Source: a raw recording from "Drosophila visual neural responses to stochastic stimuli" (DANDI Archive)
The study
The authors image neurons of the motion-detection circuit in the optic lobe of living fruit flies viewing visual stimuli. They alter ion channel expression in single cell types upstream of the direction-selective T4 (light edges) and T5 (dark edges) cells, to ask how input timing relates to the speed tuning of motion detection.

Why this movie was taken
It is one of many recordings collected to compare T4 and T5 responses between manipulated and control flies. Going by its label (T4T5_GC6f_TNT), this female is a genetic control carrying a tetanus toxin transgene with no target cell type. T4 and T5 express GCaMP6f, which brightens as calcium rises; two-photon excitation is at 930 nm. Left: fluorescence, fixed contrast. Right: dF/F against each pixel's 25th percentile in this clip, black -66% to white +747.8%, dim pixels damped. The clip covers 0 to 59.69 s, the first 780 of 12762 raw frames, 4 averaged per frame (about 0.31 s), with 1 px smoothing. Times assume 13 Hz; the series header says 3 Hz, taken to be an error. Scale, orientation and the stimulus shown are not recorded. Stored frames appear already motion-corrected, so black margins and jumps can occur; horizontal stripes or uniform flicker are probably stray stimulus light. The clip was not chosen for its content and may be uneventful.

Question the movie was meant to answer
Does calcium in T4 and T5 neurons of this control fly change during the visual session, and if so, where and when?

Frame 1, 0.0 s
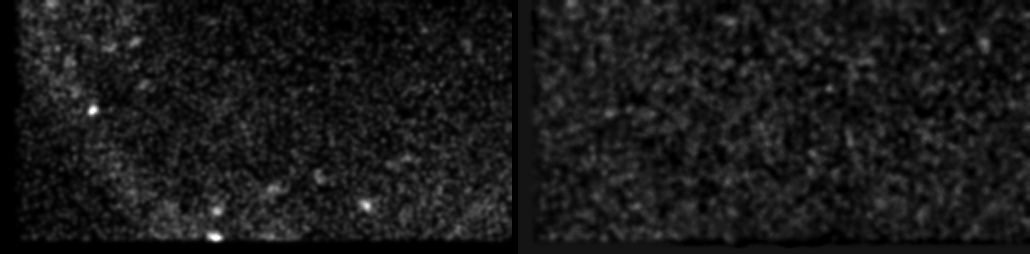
T4 and T5 neurons are the first direction-selective cells in the fly's motion pathway. From other work, T4 dendrites in medulla layer 10 compare time-shifted inputs about light edges, while T5 dendrites in the lobula do the same for dark edges. Each cell prefers one of four directions and sends its axon to the matching lobula plate layer. When inputs arrive in the preferred order, the cell depolarises, voltage-gated calcium channels open, and GCaMP6f brightens within a fraction of a second. This fly carries a tetanus toxin transgene with no target cell type, so synaptobrevin should be intact and the upstream neurons should transmit normally. It therefore gives a reference for how fast the unmanipulated circuit responds.

At the start most T4/T5 processes appear to be near resting calcium. GCaMP6f only faintly outlines a curved band of neuropil, probably one of the layers holding T4/T5 arbors, though the orientation is unknown. A few compact spots along and near it are brighter; these may be terminals or neurites with more calcium, or simply with more indicator. The dF/F map shows scattered speckle at the level of photon noise, and one slightly stronger spot is too isolated to call a response. No layer-wide activation is visible yet.

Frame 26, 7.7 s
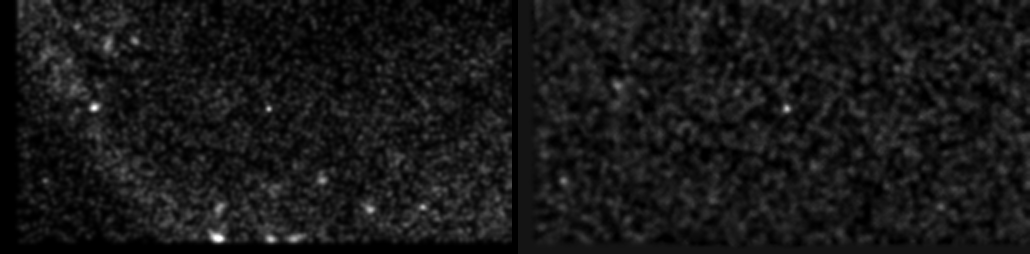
T4 and T5 neurons stay near resting calcium through these first 7.7 s, with no response shared along the curved layer or across its neighbours. If a preferred-direction edge had crossed their receptive fields, GCaMP6f would be expected to brighten for a second or so across several adjacent arbors; dF/F instead stays at speckle level. The cells are either not being driven yet or respond too weakly to detect in such dim tissue.

The compact bright spots keep their places along and near the layer, which favours neurites or terminals rich in indicator, or with steadily raised calcium, over brief responses. The spot on the layer dims and recovers between frames, but small brain movements through the focal plane could do that, and also explain the flickering profiles at the lower margin. A new pinpoint away from the layer appears only at 7.7 s, so it is probably photon noise rather than a calcium transient.

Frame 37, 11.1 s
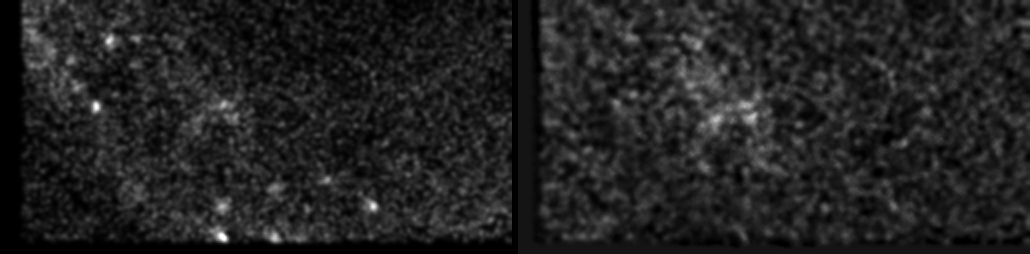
A group of neighbouring T4/T5 processes on the inner side of the curved layer is probably raising its calcium, the first response in this clip. GCaMP6f there stays at noise level through 10.8 s, then brightens by 11.1 s as a diffuse patch with a few stronger foci, in tissue that was nearly dark before. Unlike the earlier pinpoints, it spans many adjacent points, as expected if several arbors with neighbouring receptive fields were depolarised together and opened calcium channels. The rise within about 0.3 s also fits GCaMP6f.

The faint haze outside the tissue has been climbing since about 9 s, probably stray light from a brightening screen. A light edge entering view would drive T4, since T4 cells respond to brightness increments and T5 cells to decrements (PMC5582866), so these arbors are tentatively T4. Movement is still an alternative, because the tissue shifts between 10.8 and 11.1 s. However, the compact spots are no dimmer than usual, which argues against a large change in depth.

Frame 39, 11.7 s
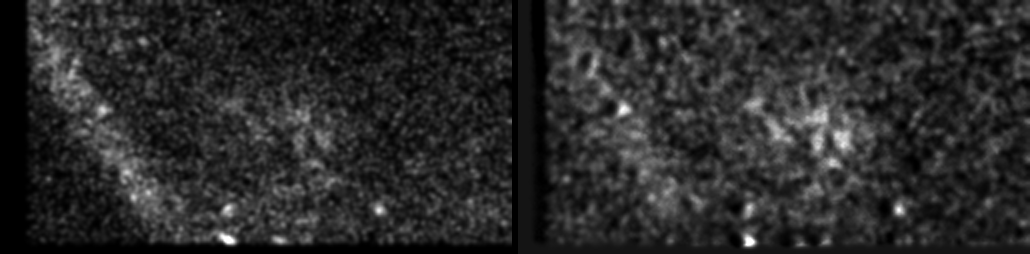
The T4/T5 arbors are probably passing a response from neighbour to neighbour. On the inner side of the curved layer, the patch seen at 11.1 s sharpens by 11.4 s into a strong, elongated group of processes. By 11.7 s that group has dropped to about half, and a separate cluster farther from the layer has brightened. Over the same 0.6 s, GCaMP6f brightens first in the upper stretch of the layer, then more in the lower stretch. Because the optic lobe is retinotopic, a moving edge could depolarise adjacent columns in this order.

The compact spots shift only slightly, far less than the active region, so sideways drift cannot explain the sequence. Their paired light and dark edges in dF/F are probably drift. Halving in 0.3 s does not call for movement either: in fly visual neurons the related indicator jGCaMP7f halves in about 0.28 s (PMC10060165). A tilt or depth change is not fully excluded, but a repeat of the same sequence with steady spots would favour calcium.

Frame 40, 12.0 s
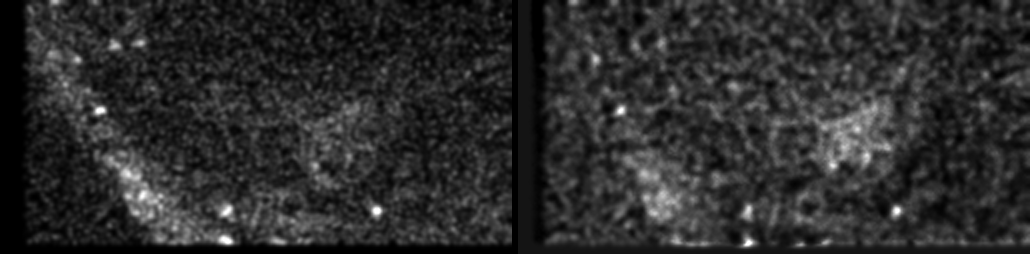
The response in the T4/T5 arbors appears to move one step further along the neuropil, and calcium now looks likelier than movement as its cause. On the inner side of the curved layer, the separate foci of 11.7 s give way to a broader, mesh-like patch centred slightly farther from the layer. Within the layer, GCaMP6f signal is now concentrated in the lower stretch, while the upper stretch dims. Both changes continue the earlier order, as expected if an edge were crossing the receptive fields of successive columns, though the stimulus is unknown.

The compact spots shift slightly toward the layer, opposite to the active patch, so drift cannot carry it there. The spots near the upper layer are also sharp again, suggesting a return toward the earlier focal plane, where this inner tissue was dark before 11 s. That partial refocusing may still explain some of the fine texture and the upper dimming.

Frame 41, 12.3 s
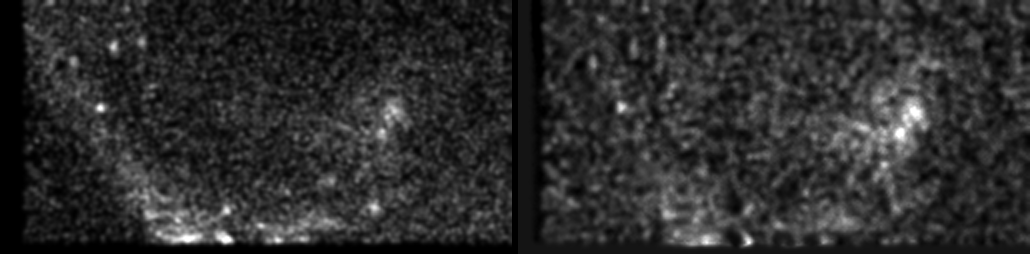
The T4/T5 response appears to advance again, in both the layer and the inner tissue, which strengthens the case for calcium following a moving stimulus. On the inner side, GCaMP6f now peaks in a chain of strong foci on the far side of the 12.0 s patch, while the mesh nearer the layer persists more weakly. A bright front with a fading trail is what successive columns should give if each opens calcium channels as an edge arrives and then clears its calcium. Within the layer, the signal has moved down from the stretch active at 12.0 s to its lower end, and it now also runs on as a thin band along the bottom of the curve. The layer therefore seems to continue around the inner tissue. Two separate arbor fields moving in step suggest matching retinotopic maps, perhaps in different neuropils, though this is a guess.

The compact spots barely move sideways. Several are dimmer than at 12.0 s, but none falls below its usual brightness, so a depth change large enough to produce the sequence is unlikely.

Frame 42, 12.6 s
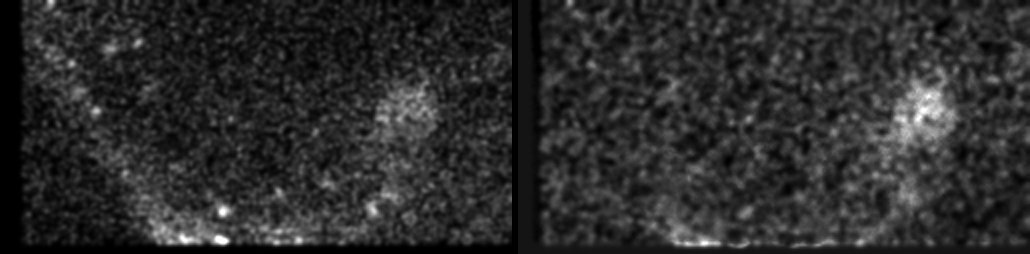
The T4/T5 response takes another step away from the curved layer, now as a broader, more even patch. On the inner side, the strong foci of 12.3 s merge into a diffuse mesh centred slightly beyond them, and the trail nearer the layer sinks almost to noise. A thin extension also appears between the patch and the bottom of the curve. It continues the band seen at 12.3 s, so it is probably the layer's own response rounding the curve and entering its far arm. This fits the next columns opening calcium channels in both fields while earlier ones clear calcium. Within the original stretch of the layer, most of the lower signal fades as the activity moves on. The thin bright line at the margin is probably a motion-correction edge and not calcium.

The compact spots shift slightly opposite to the active patch, so sideways drift cannot explain its advance. The spot on the layer dims to about its usual brightness while others are brighter than usual, so there is no clear sign that the focal plane has moved.

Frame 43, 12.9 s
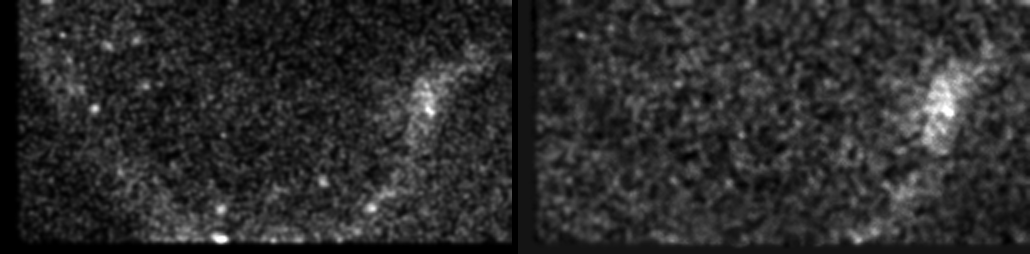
The active T4/T5 arbors now form a narrow curved band on the far side, so they probably belong to organised neuropil layers. The round, diffuse patch of 12.6 s becomes an elongated strip with a sharper outer edge, the far end of the inner tissue. Weaker GCaMP6f signal reaches from its upper end toward the far edge of the view. The tail running from its lower end to the margin is probably the far arm of the curved layer, so the extension suspected at 12.6 s looks real. In the original stretch of the layer, the last lower signal has gone in dF/F.

Neighbouring columns raising calcium as earlier ones recover would produce this. The step is modest, but it continues an outward progression that has been nearly steady since 11.1 s. The compact spots are back near their starting positions and close to their usual brightness, so a focal plane sweeping through a curved sheet is an unlikely cause. Halfway along the strip the signal is at its strongest, as if its columns were being driven at this moment.

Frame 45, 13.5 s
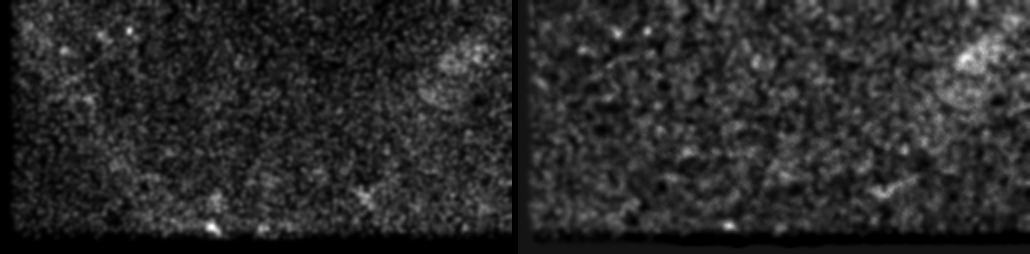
The active T4/T5 arbors hand the response along their band toward its far upper end, and the response is weakening. At 12.9 s GCaMP6f peaks midway along the strip. By 13.2 s the peak sits nearer the strip's far upper end, while the middle dims and the lower pieces sink to noise. Several compact spots, including the one on the original layer, keep their place and sharpness over this step, which favours successive columns raising and clearing calcium.

The tissue moves more at 13.5 s, and the spots smear, including the round one near the lower margin, which turns into a short branched profile. With this shift allowed for, the middle of the strip keeps less than half of its 13.2 s signal, while the far upper end keeps about 70%. The activity is therefore still passing outward, but the peak itself no longer moves far, and the movement may account for part of the dimming.

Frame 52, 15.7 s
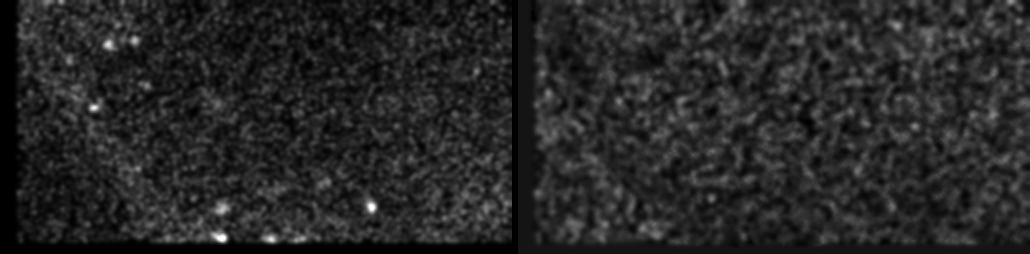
The T4/T5 arbors return to baseline, in a way that fits calcium clearance once the edge has passed. At 13.5 s the far strip still stands out. By 13.8 s its far upper end has fallen to a little under half, and a weak remnant declines further until about 15 s, while the original layer stays quiet. Losing about half the signal in each 0.3 s is not too fast for calcium: the related indicator jGCaMP7f halves in about 0.28 s in fly visual neurons (PMC10060165).

Over the same steps the tissue settles after its shift, and by 14.2 s the layer's compact spot and the round spot near the lower margin are sharp again. That movement came near the end of the sweep and cannot explain the steps before it. The haze outside the tissue rose until about 13 s and has since stayed roughly level, so the screen is probably now steadily lit. With no moving edge, direction-selective cells should fall silent, as they do here. From other work, T4 and T5 hardly respond even to full-field flashes (PMC13211874).

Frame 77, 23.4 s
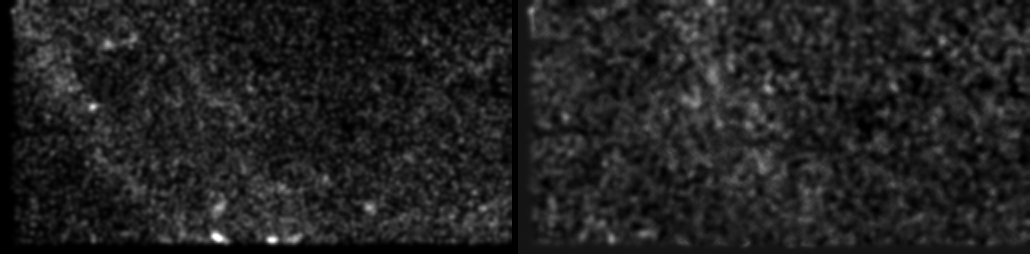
T4/T5 arbors stay near baseline from 15.7 to about 23.1 s, then a faint new response appears on the inner side of the curved layer at 23.4 s. GCaMP6f brightens there as a loose, patchy band running roughly parallel to the layer, and the layer's upper stretch brightens with it. This resembles the start of the 11 s episode, when inner tissue and the upper layer brightened early. Neighbouring columns are probably starting another calcium response, much weaker than the first but stronger than any change in the quiet stretch.

The compact spots keep their places and show no consistent loss of brightness, so a depth change is a poor explanation. Larger shifts during the quiet stretch, such as that near 19.5 s, did not produce this band. The haze outside the tissue has been falling since about 21 s, so the screen is probably darkening. A dark edge would drive T5 rather than T4, so these arbors are tentatively T5. What the signal does next should help: travel with steady spots would favour calcium.

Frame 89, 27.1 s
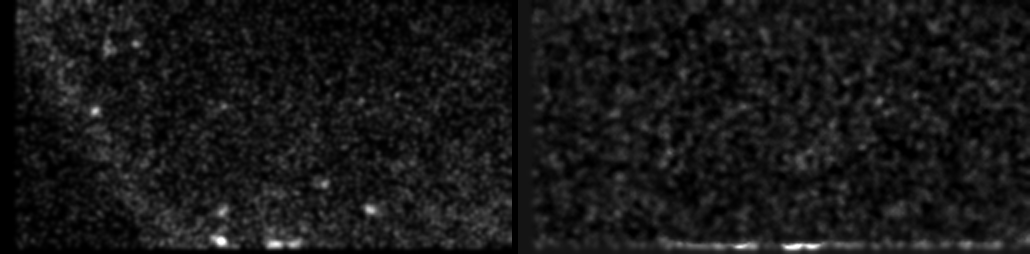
The T4/T5 arbors repeat, more weakly, the travelling sequence of the 11 s episode, which makes a calcium response to a moving stimulus very likely. The faint inner band of 23.4 s becomes a diffuse patch farther from the curved layer by 24.0 s and moves on by 24.6 s. It reaches the far strip by 25.2 s and that strip's far upper end by 25.8 s. Within the layer, GCaMP6f again favours the upper stretch first, then the lower one at 24.6 s. The inner front travels at practically the same pace in both sweeps, as expected if edges moving in one direction at one speed depolarised successive retinotopic columns.

The two edges probably differed in contrast. The haze outside the tissue rose during the first sweep but falls during this one, so a dark edge probably drove T5 along the path taken earlier by T4. Between 24.6 and 25.2 s the main compact spots largely hold their places while the patch travels. The tissue does shift at 25.8 s, late in the sweep. By 26.5 to 27.1 s the arbors are back at baseline; the bright lower line is a motion-correction edge.

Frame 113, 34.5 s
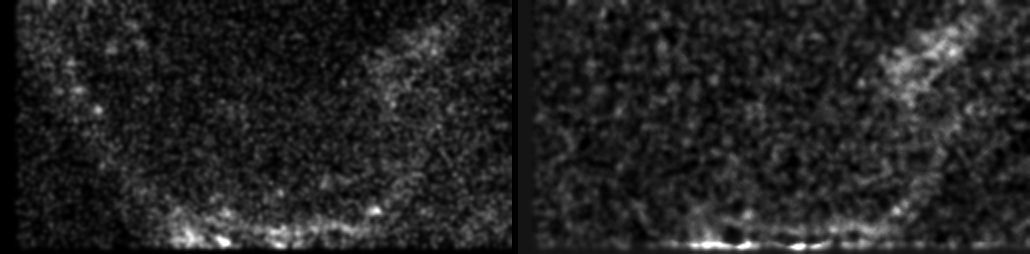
The T4/T5 arbors are active a third time, and this response starts at the far end. GCaMP6f stays at speckle level from 27.1 to 33.5 s. At 33.8 s a patch lights the far upper end of the inner tissue, and by 34.5 s it has spread inward. By then a thin band also runs from outside this patch down to the bottom of the curve and along it to the original layer. This supports the layer being a continuous curve around the inner tissue, with the broad far patch a separate, inner field. In the two earlier episodes, inner tissue beside the original layer brightened first and the far upper end roughly 2 s later. Here the far end leads, so the stimulus has probably moved in the opposite direction.

The haze outside the tissue is climbing again, from about 33.5 s, so this is probably a light edge driving T4, as in the first sweep. The layer spot and the round lower spot shift only slightly, so sideways drift is not the cause, though a small focal shift may contribute. Activity travelling back toward the original layer would support reversed motion.

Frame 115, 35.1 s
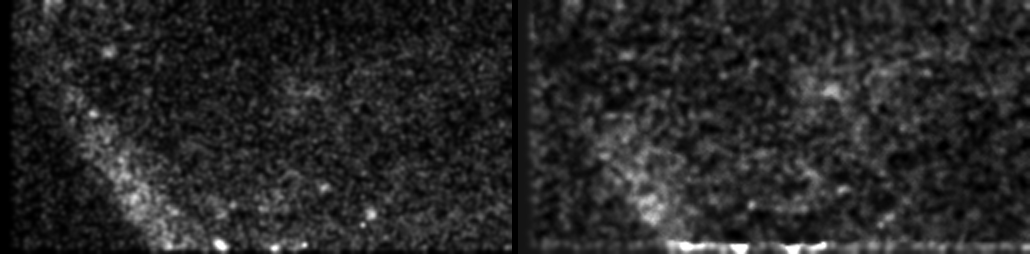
The T4/T5 arbors now carry the activity back toward the original layer, the result the 34.5 s note said would support reversed motion. The far-limb patch weakens and moves inward by 34.8 s. By 35.1 s little of it remains, and a small, weaker patch has appeared in the inner tissue closer to the original layer. Within that layer, GCaMP6f brightens first at the lowest visible end, then up its length by 35.1 s, whereas both earlier episodes favoured the upper stretch first. Reversed order in both arbor fields is what an edge crossing the same columns the other way should give, and the mixed T4/T5 population includes cells tuned to opposite directions.

The layer spot and the round lower spot remain visible and drift slightly downward while the layer's activity climbs, so sideways drift cannot explain it. The far patch falls by about half with each 0.3 s, a plausible rate for GCaMP6f as calcium is cleared. A brain tilt would have to reverse exactly with the stimulus to mimic this, which is unlikely though not excluded.

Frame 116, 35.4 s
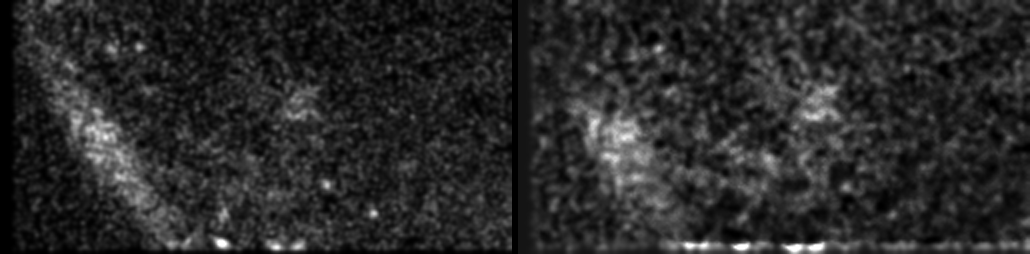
The T4/T5 response continues in the reversed direction, most clearly within the original layer. At 35.1 s GCaMP6f there peaks near the lowest visible end; by 35.4 s the peak lies well up the layer, and the lower stretch keeps only a weak trail. This is what columns should give if an edge drives them one after another, with the most recent still admitting calcium through open channels and earlier ones clearing it. The inner patch becomes broader and stronger but moves only slightly toward the layer, with faint scattered signal appearing between the two. The two arbor fields are therefore not advancing by equal steps, and the inner tissue may be recruiting more arbors rather than shifting cleanly.

The two inner lower spots move hardly at all, so sideways drift cannot carry the layer's peak this far. However, the upper pair sharpens, the round lower spot dims, and the layer spot is no longer distinct, so a small tilt favouring the upper tissue could exaggerate the climb.

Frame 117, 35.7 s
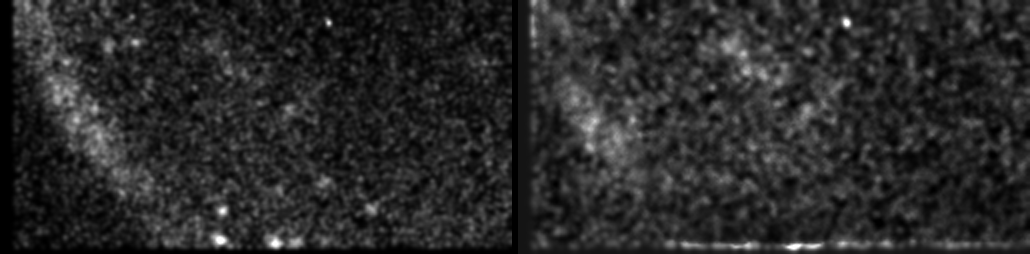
The T4/T5 arbors now carry the reversed response a clear step back toward the original layer through the inner tissue. The inner patch of 35.4 s drops to a weak remnant, while GCaMP6f brightens in a new, elongated group of processes nearer the layer's upper stretch. One column group clearing calcium as the next admits it would give this lead and trail, so travel now looks more likely than the in-place recruitment suggested at 35.4 s. Within the original layer, the middle stretch falls to about two thirds and its lower trail fades, while the uppermost visible end, quiet at 35.4 s, brightens strongly. The layer's response is therefore still climbing, in step with the inner tissue.

The compact spots shift slightly up, far less than either front moves, so drift explains little of the climb. The two inner lower spots blur while one near the lower layer sharpens, so a small change in depth or tilt may contribute. The new isolated bright point is too small to count as a response.

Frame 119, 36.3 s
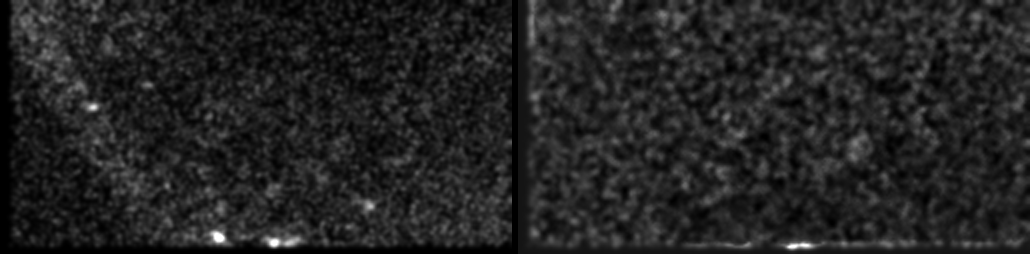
The T4/T5 arbors return to baseline, ending the third episode in the order in which they were driven. In the original layer the lower and middle stretches fade first, while the uppermost visible end stays active at 36.0 s and keeps about half of that signal at 36.3 s. In the inner tissue, only a faint trace remains at 36.0 s, slightly nearer the layer, as one last step in the reversed direction might give. It is gone by 36.3 s.

From 35.7 to 36.3 s, the layer's middle stretch loses more than half its signal in each 0.3 s. This is fast, but not far from the half-decay of about 0.28 s reported for the related indicator jGCaMP7f in fly visual neurons (PMC10060165), so calcium clearance could explain most of it. The layer's compact spot stands out again at 36.0 s, probably because the active arbors around it have dimmed, although one upper spot dims too and a slight depth change is possible. Fading in sequence, last where the front arrived last, is better explained by travelling calcium than by the whole tissue leaving focus.

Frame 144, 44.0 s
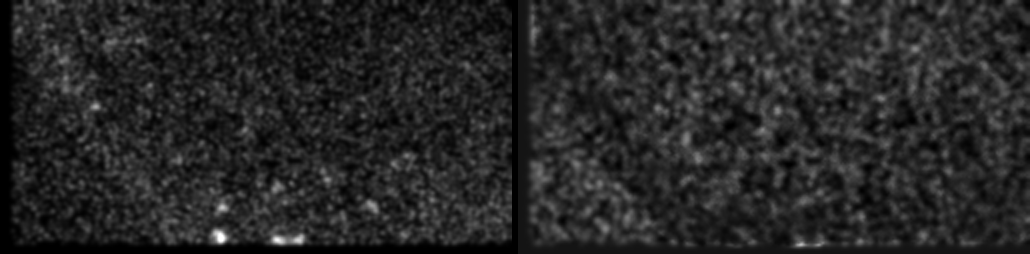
T4 and T5 arbors stay near resting calcium from 36.3 to 44.0 s, with neither the original layer, the inner tissue nor the far limb showing a group response. GCaMP6f changes remain scattered speckle that does not persist or travel. The haze outside the tissue finishes rising by about 38 s and then stays high, so the slight haze beside the lower layer at 44.0 s is probably stray light from a steadily lit screen. Direction-selective cells need a moving edge, so silence under steady light is expected. At the earlier spacing, the next response would begin around 45 to 46 s.

This pause also tests the movement explanation. The layer's compact spot dims by 37.5 s, sharpens at 42.8 s and dims again, and the upper pair comes and goes, so the tissue probably still shifts slightly in depth. Near 39.5 to 40 s it also shifts sideways about as far as during much of the third sweep. None of this lights up the inner tissue, which favours calcium for the earlier sweeps.

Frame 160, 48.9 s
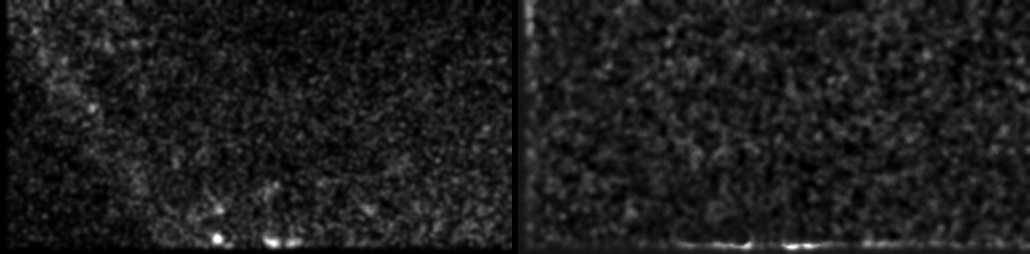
The T4/T5 arbors respond a fourth time, close to the predicted 45 to 46 s, and again in the reversed direction. GCaMP6f stays at speckle level until 45.8 s; at 46.2 s a weak patch begins to light the far limb's upper part. By 47.4 s the activity lies in the middle of the inner tissue, and by 48.0 s a fainter trace is closer to the original layer. The layer itself brightens around its compact spot at 47.4 s and again at 48.0 s, too weakly to show which way the signal runs along it, and all is at baseline by 48.9 s.

Two outward sweeps followed by two inward ones, about 12 s apart, are what edges shown in each of two directions should evoke as successive columns open calcium channels. The haze outside the tissue falls during this sweep, as it did during the second, so this is probably a dark edge driving T5. The weaker layer responses in the second and fourth sweeps may therefore reflect T5 rather than T4, although adaptation or focus could contribute. The main lower spots stay nearly fixed while the patch travels, favouring calcium.

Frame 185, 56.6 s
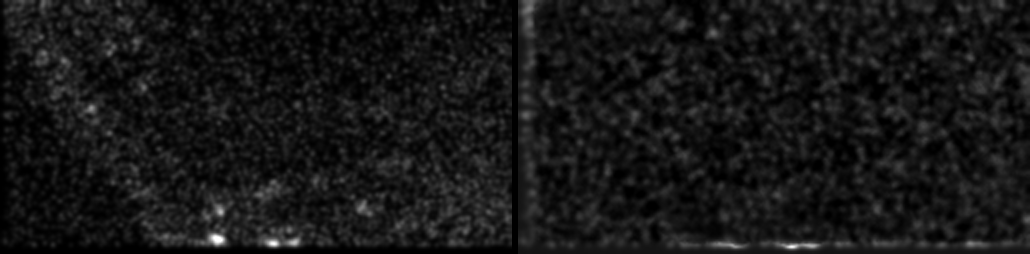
T4 and T5 arbors show no group response from 48.9 to 56.6 s, so they are probably between effective stimuli again. GCaMP6f stays at speckle level in the original layer, the inner tissue and the far limb. The few brighter points, such as one at 55.4 s, neither persist nor spread to neighbours as a driven set of columns would. The bright lower line remains a motion-correction edge.

The layer's compact spot is clear at 50.2 and 51.4 s and weak by 55.4 s, and the upper pair also varies, yet the inner tissue stays dark. As in the 36 to 44 s pause, small shifts in depth therefore do not produce a sweep, which again favours calcium for the four earlier episodes. The haze outside the tissue has fallen to its low level by about 51 s and stays there, so the screen is probably dark. If the pattern holds, the next sweep should come when that haze begins to climb again.

